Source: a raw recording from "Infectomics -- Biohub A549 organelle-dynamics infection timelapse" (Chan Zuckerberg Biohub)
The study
The archive collects 3D timelapses of live A549 human lung adenocarcinoma cells carrying fluorescent reporters, on a combined label-free and light-sheet microscope (Mantis). With this marker pair, 81 fields each were filmed for uninfected cells (well B2), dengue virus at MOI 5 (B3) and Zika virus at MOI 5 (B4).

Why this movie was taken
It is one of the 81 dengue fields, not chosen for what it shows, and may be uneventful. Left panel: fluorescence, green = CAAX-mScarlet (plasma membrane), magenta = H2B-IFP (nucleus). Right panel: label-free phase of the same field, one plane. There are 11 frames, 120 min apart, from 5 to 25 h after infection (taking the archive's 'hours post perturbation' as the first frame); 0.260 µm per pixel. No channel reports which cells are infected. The fluorescence is a projection that may not span the cells' whole depth, shown at gamma 0.7 with fixed contrast; the brightest parts can saturate. Bleaching, drift and focus are uncorrected. Fields of one well can overlap, so they are not independent replicates.

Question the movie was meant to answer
What, if anything, changes in cell shape, plasma membrane, nuclei and cell number over this period in the dengue-exposed well, and does it differ from the uninfected and Zika wells?

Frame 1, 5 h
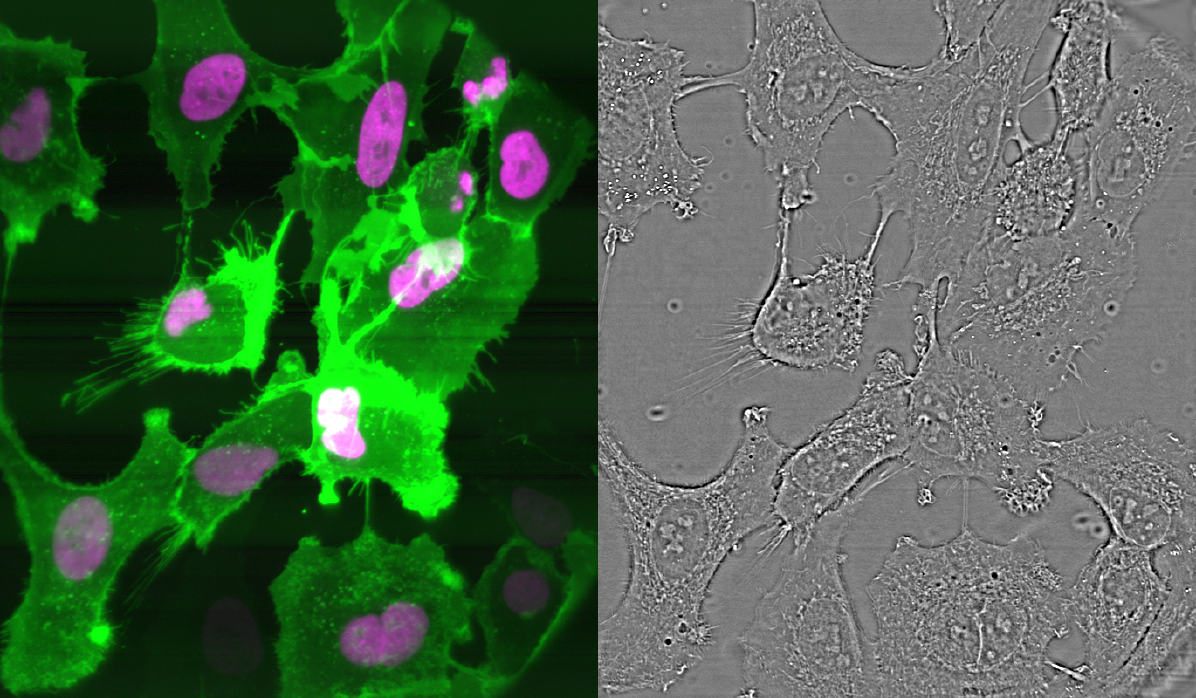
These are A549 cells, lung adenocarcinoma epithelium that spreads, crawls and divides on the substrate. CAAX-mScarlet, held by a lipid anchor on the inner face of the plasma membrane, outlines each cell's surface, while H2B-IFP marks chromatin. In other work, dengue enters by endocytosis, fuses from acidified endosomes and replicates its RNA on remodelled ER, with new virions usually released from roughly half a day onward. At 5 h, infection should therefore be at early translation and replication, and the movie asks whether later stages alter shape, membrane, nuclei or survival.

For now most cells are adherent and well spread, with smooth oval nuclei and clear nucleoli in phase, in a loose, subconfluent network. Reporter expression varies widely, and several lower cells are barely labelled. The large lower cell already holds two closely apposed nuclei in phase, so it is probably binucleate. The compact central cell, tied to neighbours only by thin processes, bristles with fine filopodia or retraction fibres; its strongly labelled neighbour carries ruffles and long processes, some lying over another cell's nucleus in the projection.

Two small cells at the upper right hold bright, irregular H2B pieces, and both look compact and granular in phase. They could be daughters re-forming nuclei after division or cells dying by apoptosis; the projection may also miss part of the nuclei in such thick cells. One frame cannot decide.

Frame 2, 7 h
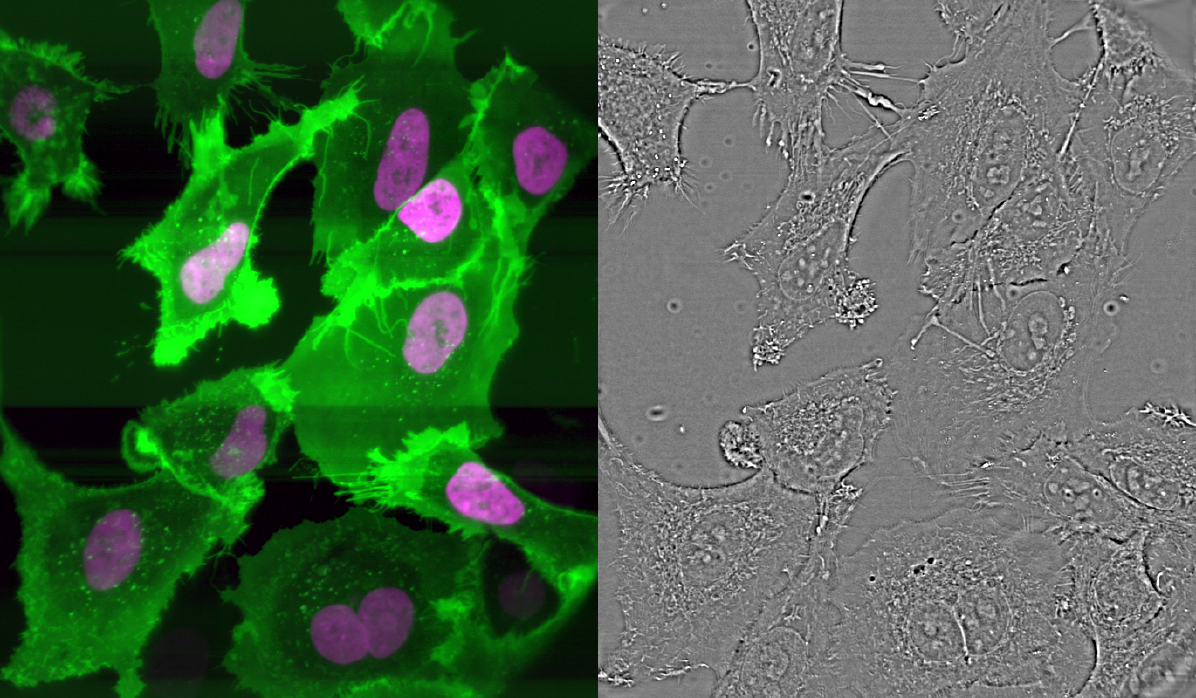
The cells are still motile and adherent, and neighbours have rearranged as some pulled away and others spread into the freed space. The compact central cell has extended into an elongated shape touching the cell above, losing most of its fine fibres and forming dense membrane ruffles, probably through actin-driven protrusion. The strongly labelled cell has apparently crawled about 40 µm toward the lower right, and the large cell above has spread into the space it left. In the large binucleate cell, H2B now separates the two nuclei and a faint, round H2B body about 4 µm wide beside them, probably a micronucleus; no division is seen.

The two compact cells with clumped chromatin are more likely new daughters than dying cells. An intact, strongly labelled nucleus lies in a spreading cell close to where the lower one was. At the upper one's place phase shows a textured cell that the fluorescence does not cover, so its nucleus cannot be judged. Death followed by replacement remains possible in two hours.

Nothing here points to dengue damage; such remodelling is ordinary for A549 cells. A background step across the field rules out comparing membrane brightness.

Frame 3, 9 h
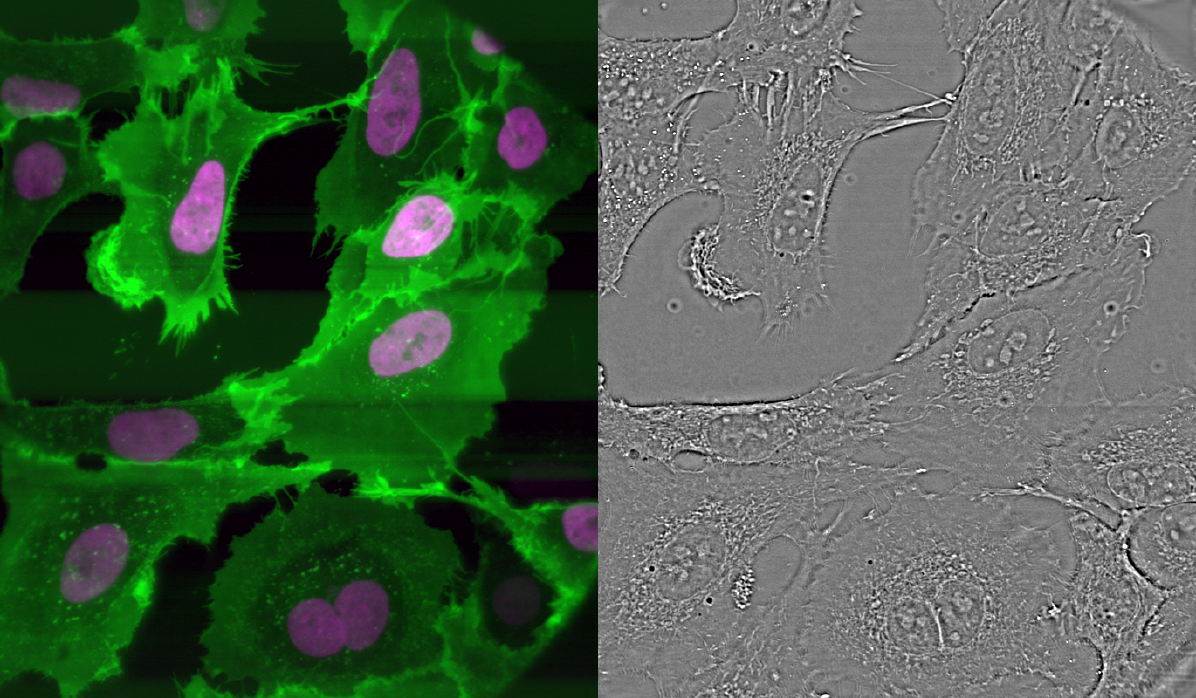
The cells keep crawling and renewing contacts, with no sign of failing health. The central cell has traded its two dense ruffled lobes for a broad lamella ending in a thick ruffle on its left and a fringed, tapering lower end. It probably relies on local actin assembly to change direction, while a taut process still ties it to its upper-right neighbour. Its bent nucleus is now a smooth teardrop, so the earlier deformation was reversible and probably mechanical.

The small cell at the lower left has stretched along its neighbours; its indented nucleus is now oval, and its ruffled end overlaps the large cell. The strongly labelled lower-right cell has moved farther outward, leaving thin strands. Two nuclei now lie at the upper left where one was visible, but entry from outside the field is as plausible as division.

The binucleate cell keeps both nuclei closely apposed. No nucleus is fragmented, so dengue-specific damage remains undetectable, though early replication could be under way unseen.

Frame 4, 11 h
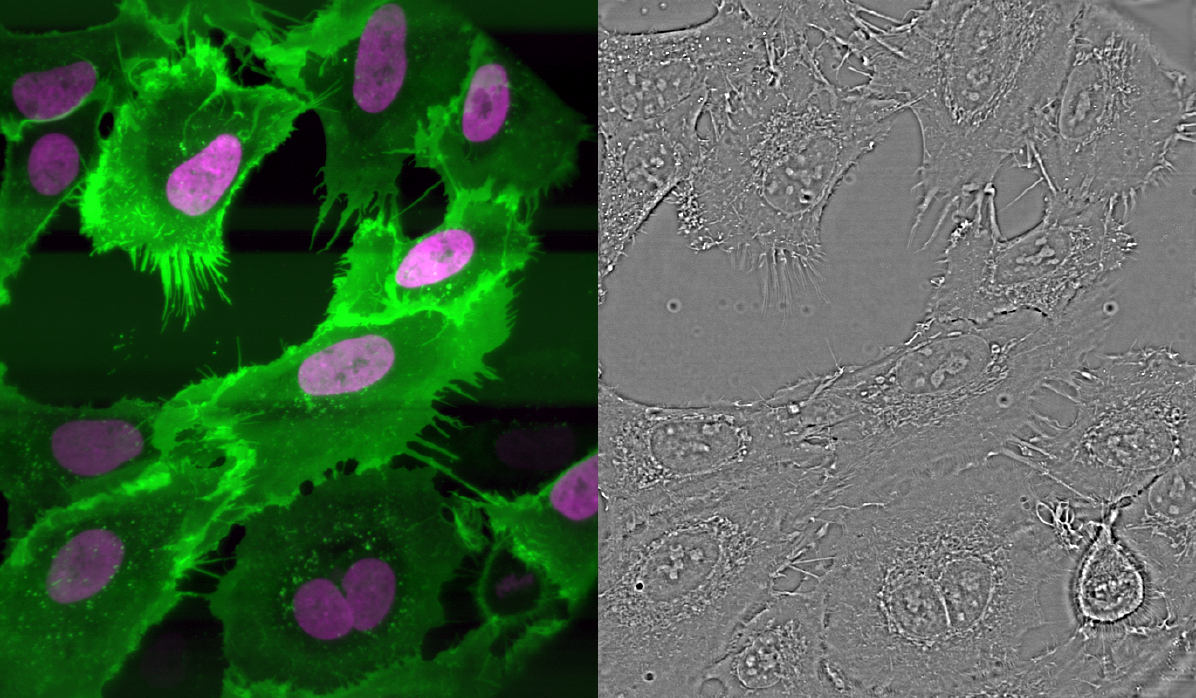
The most telling change is in the barely labelled cell beside the binucleate one, which has drawn in and rounded. In phase it is now a bright-edged teardrop, with fine retraction fibres still anchoring it and a knot of membrane loops at its tapered end. Its faint H2B has gone from an oval nucleus to an irregular, roughly bar-shaped mass, so it is probably entering mitosis, with chromosomes condensing or aligning. Early death or detachment could look similar; two daughters next would settle it.

The rest of the sheet keeps crawling. The central cell has withdrawn its lower tip, leaving a comb of retraction fibres over ground it just covered, and the taut tether has given way to a broader contact. The large cell to its lower right has elongated toward the lower left, its nucleus following and its rear trailing fibres. Its front meets the small left-hand cell, whose nucleus has moved away, perhaps through contact repulsion.

Interphase nuclei remain smooth, so dengue damage is still not evident.

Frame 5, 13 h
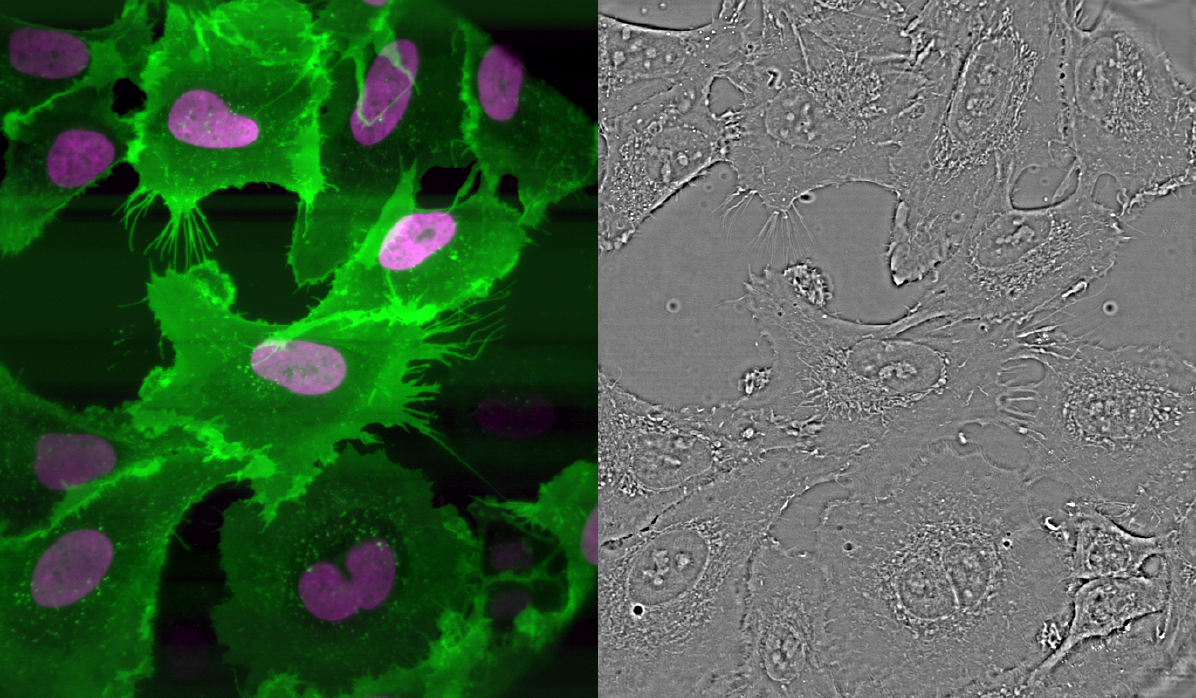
The rounded, barely labelled cell has completed division, which settles the 11 h question in favour of mitosis. Two small, compact cells lie side by side in its place, each with a faint H2B mass and granular phase texture, and they have already begun to re-spread. Each H2B mass covers about 55 to 60 µm², roughly half the 116 µm² of the single nucleus before mitosis, as expected for nuclei still re-expanding. Two hours after a metaphase-like bar, daughters are therefore still compact. Cell cycling continues in this well, though this cell's infection status is unknown.

The large elongated cell has changed direction, pushing a broad lobe up into the open gap. Its two ruffled tips, dense in phase, suggest active actin-driven protrusion, while retraction fibres trail from its opposite side. The central cell has withdrawn upward, its fibres gathered to a point and its nucleus turned and indented, probably mechanically. Its right-hand neighbour has filled its fingered edge into a smooth lamella.

The binucleate cell still has two nuclei, and no nucleus is fragmented, so dengue damage remains undetectable.

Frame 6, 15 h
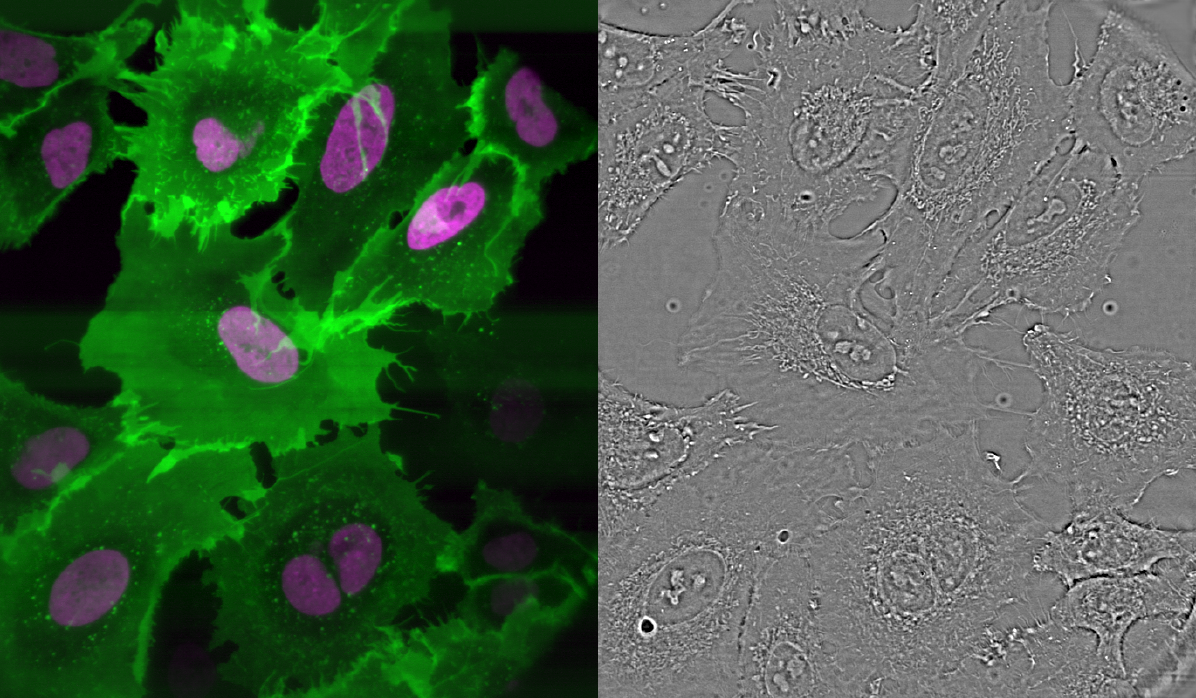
The large elongated cell has turned its upward lobe into a broad, thin lamella that fills most of the open gap and meets the central cell above. Its two dense ruffled tips have flattened, which suggests that protrusion gained adhesion and became spreading. Its nucleus has turned and moved toward the new front, with granules and thread-like organelles, probably mitochondria, fanning out ahead. On its opposite side many retraction fibres are gone, and a gap has opened as the poorly labelled right-hand neighbour drew back, still linked by thin strands.

The central cell has lost its long fibres and now bears short surface projections and a ruffled edge, so it is probably thicker and more contracted. Its H2B patch has shrunk, but phase still shows a larger oval nucleus with nucleoli, so incomplete depth coverage is likelier than pyknosis.

The two daughters have flattened further, and the binucleate cell's nuclei are more distinct. No dengue-specific change is evident.

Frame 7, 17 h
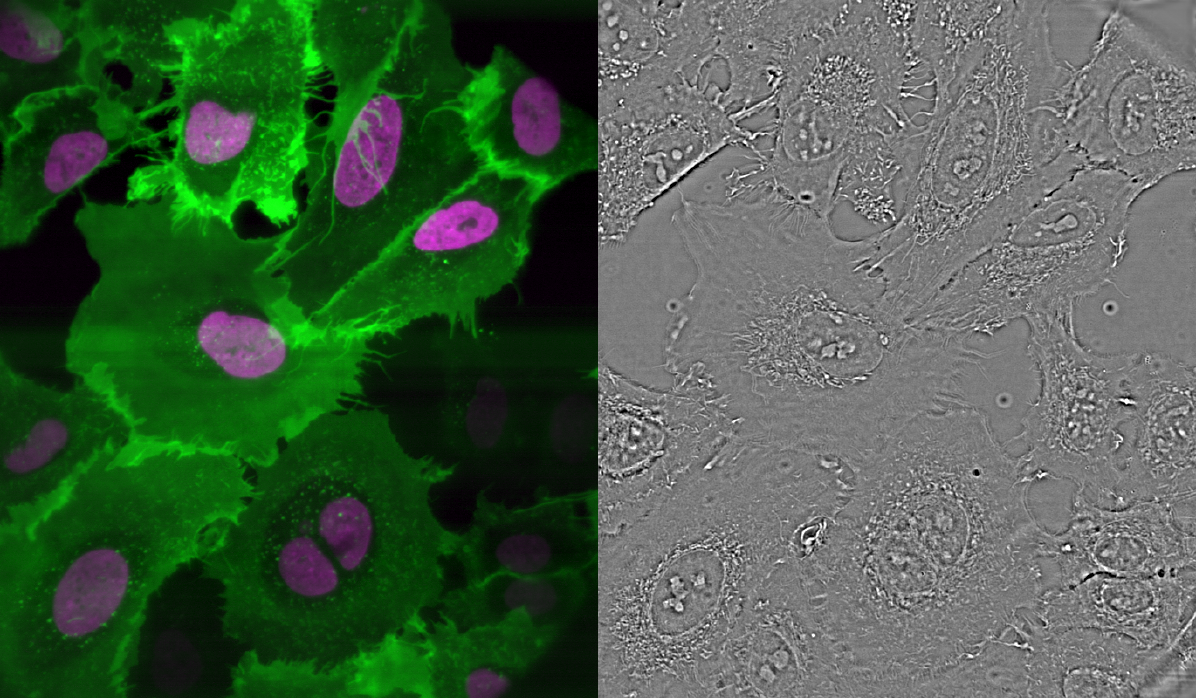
A second poorly labelled cell has probably moved in from the field edge on the right. The resident cell there has narrowed, and a new cell now lies beside it, touching the edge, with an interrupted boundary between them. Division is unlikely. Both cells are already flat with large, nucleolated nuclei of about 145 µm² each, against 178 µm² for the single nucleus at 15 h, whereas the daughters of the 11 h mitosis were still compact at 13 h, with H2B masses under 60 µm². Those daughters now have clearer oval nuclei with nucleoli, consistent with continued interphase re-spreading.

The central cell has narrowed, opening gaps on both flanks crossed by retraction fibres, while it keeps two dense, ruffled ends below, probably contraction combined with local protrusion. Its H2B area has expanded again to a notched nucleus, which supports incomplete depth coverage over pyknosis at 15 h. The large cell below extends its thin lamella farther left, its nucleus turning and following as its right margin withdraws.

With motility, re-spreading daughters and intact nuclei, dengue damage is still not evident.

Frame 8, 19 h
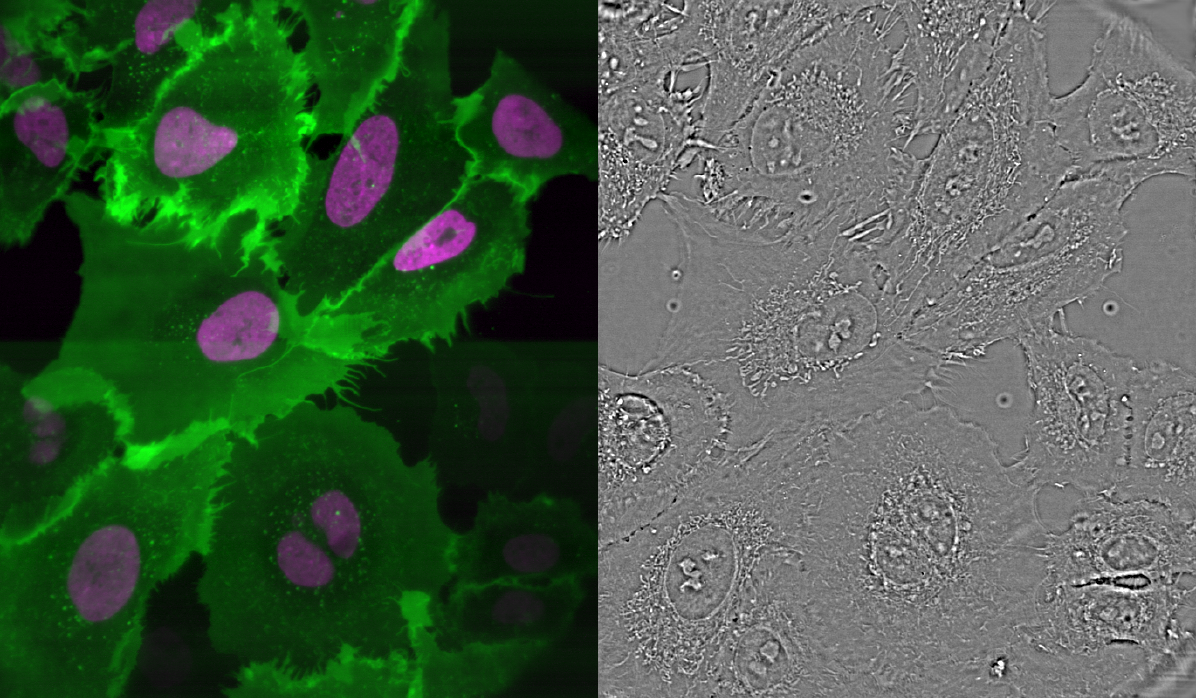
The central cell has re-spread, reversing the narrowing seen at 17 h. Its body has broadened, closing most of the flanking gaps, and the dense projections over its surface have given way to a flatter membrane with scattered puncta. Its ruffles now sit mainly at the edge, where a fringed lower front advances over or against the large cell's lamella. Its notched nucleus is a smooth teardrop again, so this is probably another reversible, mechanical cycle of contraction and spreading. The neighbour's nucleus has lost most of the membrane processes lying over it.

The small left-hand cell deserves watching. Its H2B has become patchy and irregular, while phase shows a thick, dark-rimmed, granular body around the nucleus, although the cell keeps a broad lobe. Early mitotic rounding, stress or incomplete depth coverage could each explain this, and infection cannot be assigned.

The daughters of the 11 h mitosis persist with oval nuclei, as do the two poorly labelled cells side by side on the right, and the binucleate cell's nuclei remain intact. A nucleus newly visible at the upper edge probably moved in. No clear dengue damage is evident.

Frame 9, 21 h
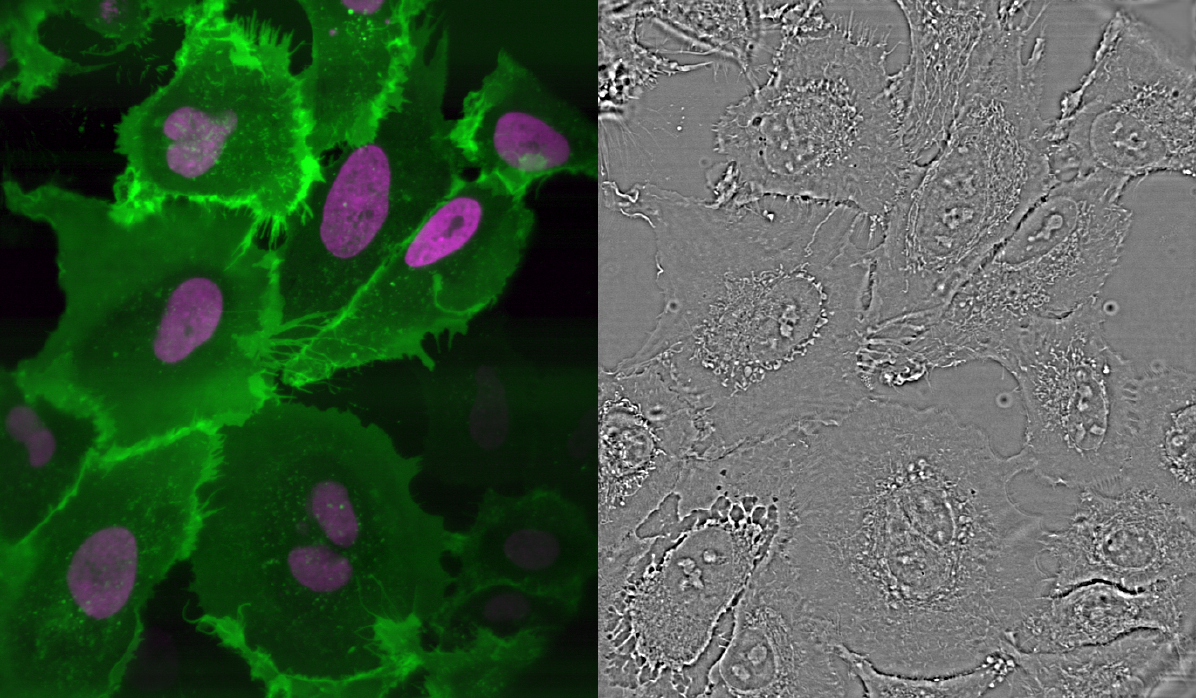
The central cell has drawn in its front, and its H2B has gone from a smooth teardrop to a deeply lobed shape. Its fringed lower edge has pulled off the large cell's lamella, leaving short fibres. The lobes stay connected and phase still shows a nuclear outline with nucleoli beside a dense organelle cluster. Indentation, or a projection that misses part of the nucleus, is therefore likelier than fragmentation.

At the upper-left edge a coarse, dense granular clump has appeared in phase, without condensed H2B in view. The upper-left neighbour has withdrawn from here, leaving membrane remnants and a fan of retraction fibres on the substrate that leads toward the clump. It may be that cell rounding up or dying, or other material drifting in. The large cell extends a tip into the vacated space; its nucleus has followed leftward, while fibres still tether its rear.

The lower-left cell now shows scalloped, vacuole-like loops around its body in phase. CAAX still outlines a broad cell with a smooth oval nucleus, so these may be membrane folds, vacuoles or sudden contraction between exposures. This could be stress, but cannot be assigned to dengue.

The small left-hand cell has a smoother, two-lobed H2B mass and a nucleus in phase, which weakens mitotic rounding at 19 h.

